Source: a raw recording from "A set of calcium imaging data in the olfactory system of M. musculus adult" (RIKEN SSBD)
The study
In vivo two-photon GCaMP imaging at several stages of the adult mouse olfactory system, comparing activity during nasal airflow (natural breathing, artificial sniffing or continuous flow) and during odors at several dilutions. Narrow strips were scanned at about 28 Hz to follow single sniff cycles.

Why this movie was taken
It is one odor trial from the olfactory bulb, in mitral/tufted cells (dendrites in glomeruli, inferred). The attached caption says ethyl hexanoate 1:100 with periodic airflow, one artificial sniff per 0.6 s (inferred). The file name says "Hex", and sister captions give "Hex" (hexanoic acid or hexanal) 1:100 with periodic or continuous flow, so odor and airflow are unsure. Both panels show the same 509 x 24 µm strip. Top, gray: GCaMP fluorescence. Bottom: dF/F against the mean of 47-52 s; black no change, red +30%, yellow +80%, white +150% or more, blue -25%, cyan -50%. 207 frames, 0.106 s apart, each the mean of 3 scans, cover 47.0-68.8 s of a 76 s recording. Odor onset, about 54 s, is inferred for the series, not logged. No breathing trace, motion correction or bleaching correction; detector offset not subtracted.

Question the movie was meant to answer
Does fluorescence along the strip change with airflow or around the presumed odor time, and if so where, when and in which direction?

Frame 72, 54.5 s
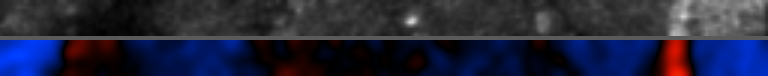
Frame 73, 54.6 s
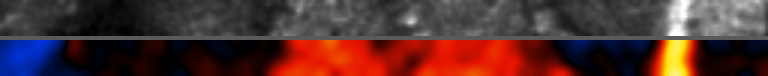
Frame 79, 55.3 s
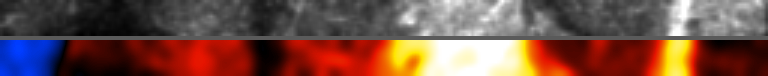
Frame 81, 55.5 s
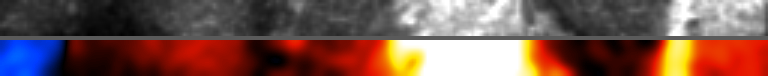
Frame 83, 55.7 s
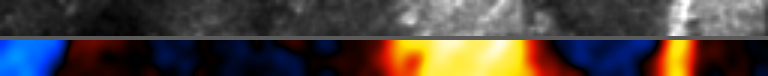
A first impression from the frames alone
A band too narrow for a typical glomerulus responds first, stays high between pulses, then shuts off while odor still drives the strong lobe. Frames: the band rises one averaged frame (about 0.1 s) before the lobes and holds about 90–115% while neighbours drain between pulses. It then declines through 56.3, 56.9 and 57.6 s, as the response thins to a tilted streak, and is gone by 59.4 s, while the strong lobe still pulses near full height. Before odor the band sometimes stood out as its own stripe (48.2 and 51.3 s). Established: mouse glomeruli are several times wider, and external tufted cells respond early and strongly to sensory input. Inference: this may be a few tufted-cell dendrites, or the grazed edge of a fast, strongly adapting glomerulus. Loss of odor or bleaching cannot explain a stop confined to the band.

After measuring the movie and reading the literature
Narrow olfactory strip responds first, then fades
In one trial in a mouse's smell centre, a strip about 13 micrometres wide next to a brighter patch lit up about a tenth of a second before its neighbours and faded to about a seventh of its peak over six seconds of odor; in four trials with another odor it was never first and responded weakly, so it is most likely the edge of a separate odor-processing unit.

The limits come first: there is one ethyl hexanoate trial, no z-stack and no cell label, so the lead and decay are single-trial facts and the identity of the strip is inferred.

A strip about 13 µm wide beside the bright tuft crosses the whole 24 µm of the recording. With the sniff rhythm subtracted, it is 8-11 SD up one frame before other regions, a lead of about 0.1-0.16 s, in 4 of 4 row groups. The onset jump is five times the largest jump before odor. Averaging three scans cannot make this, because each scan crosses every column. Clipping (up to 29% of pixels) flattens the plateaus only. The high floor between sniffs holds for two or three cycles while the strong lobe swings by half.

The strip does not shut off. With the tuft signal removed it decays with a time constant near 2 s, keeps 14% of its peak in the last second of odor, and reaches baseline only after odor. Its sniff pulses continue. The first reader's frames at 56.9, 57.6, 58.7 and 59.4 s are each the lowest of their neighbourhood, and the tuft beneath is falling.

It is a unit separate from both neighbours in 5 of 5 movies of this strip: fluctuations in the top rows predict the bottom rows of the band (r 0.67-0.88), against -0.37 to 0.42 at interior controls. Band-only events before odor are less secure, clear in 2 of 5; two others were shared with another lobe.

With Hex the strip is 2.4-4 times weaker and first in 0 of 4 trials, crossing one to three frames after the earliest region. Whole lobes adapt strongly in those trials (4 of 4). Early onset is therefore not a fixed property of the strip, and decline is not peculiar to it. I favour the edge of a neighbouring glomerulus (about 60%) over a few tufted dendrites or a border cell (about 28%). The uneven late response, strongest in the upper rows, speaks for the second. What causes the adaptation is untested.

The behaviour is known. The nearest paper opened reports glomeruli that differ in latency for one odor, differ between odors, and adapt or sustain; glomerulus-specific latencies spread over about 150 ms. All that is left as new is the narrow width, which a tilted section would explain. The source paper could not be found.

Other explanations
(a) A few tufted or external tufted dendrites, or a juxtaglomerular cell at the border: about 28%. For: 10-13 µm width, border position, early strong onset, late tilted streak in upper rows. Against: even early response across 24 µm; never first with Hex (0 of 4). Decisive test (z-stack, cell label) cannot be run here.
(b) Subregion of the tuft's own glomerulus: about 10%. For: the band shares the tuft's airflow rhythm (R2 0.83, weight 0.77), though overlapping optical section would do this. Against: split-row correlation 5 of 5 and distinct odor response.
(c) Motion or focus: about 2%. Against: tuft shift during odor 0.02, 0.01 px in this movie; band columns recur in 5 of 5. In the two continuous-flow movies the tuft estimate is noisier (SD 0.8-1.3 px).
(d) Display: clipping, trough-timed frames and the falling tuft create the look of a shut-off, but not the lead. All columns share the same 3-scan average.

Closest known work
Nearest: PMC8059884 (passages opened): glutamate drive onto mitral/tufted dendrites; glomeruli activated by one odor differ in onset latency, one glomerulus differs between odors, and sustained, adapting and facilitating types occur and correlate with calcium. Same: all elements of this finding. Differs: whole glomeruli. Left as new: only that the unit seen is a 13 µm strip, which is probably sectioning.
PMC6397951 (passages opened): juxtaglomerular onset latencies span about 150 ms and are set by the glomerulus. Same scale of lead; differs in cell type.
PMC8474650 (passages opened): bulb output adapts over repeated odor while input stays stable; slower time scale.
PMC3578271 (passages opened): about 80% of responding juxtaglomerular cells lie within 20 µm of the glomerular border; relevant to rival (a).
PMC6597857 (passages opened): mitral and superficial tufted timing largely overlap, apart from a CCK subpopulation, so early onset does not identify a tufted cell.
PMC6768483 (opened): only references returned, not used.

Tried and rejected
Correlation of the band with its own columns includes the seed and display smoothing, so it was replaced by the split-row test with control positions. Shift estimates at x 398-425 and 530-560 reach about 1 px during odor in the main movie; responding neuropil changes those windows, so the tuft window was relied on, but a small shift there cannot be wholly excluded. A first attempt failed on a library argument. Exponential fits to three of the four Hex bands hit or approached bounds; windowed means used. Regression with the right lobe is unsafe during Hex, when that lobe responds, so late Hex residuals were not interpreted. Threshold times in oscillating regions caught ordinary sniff peaks; phase-subtracted scores used. Hex windowed means in a check for the band include tuft signal.

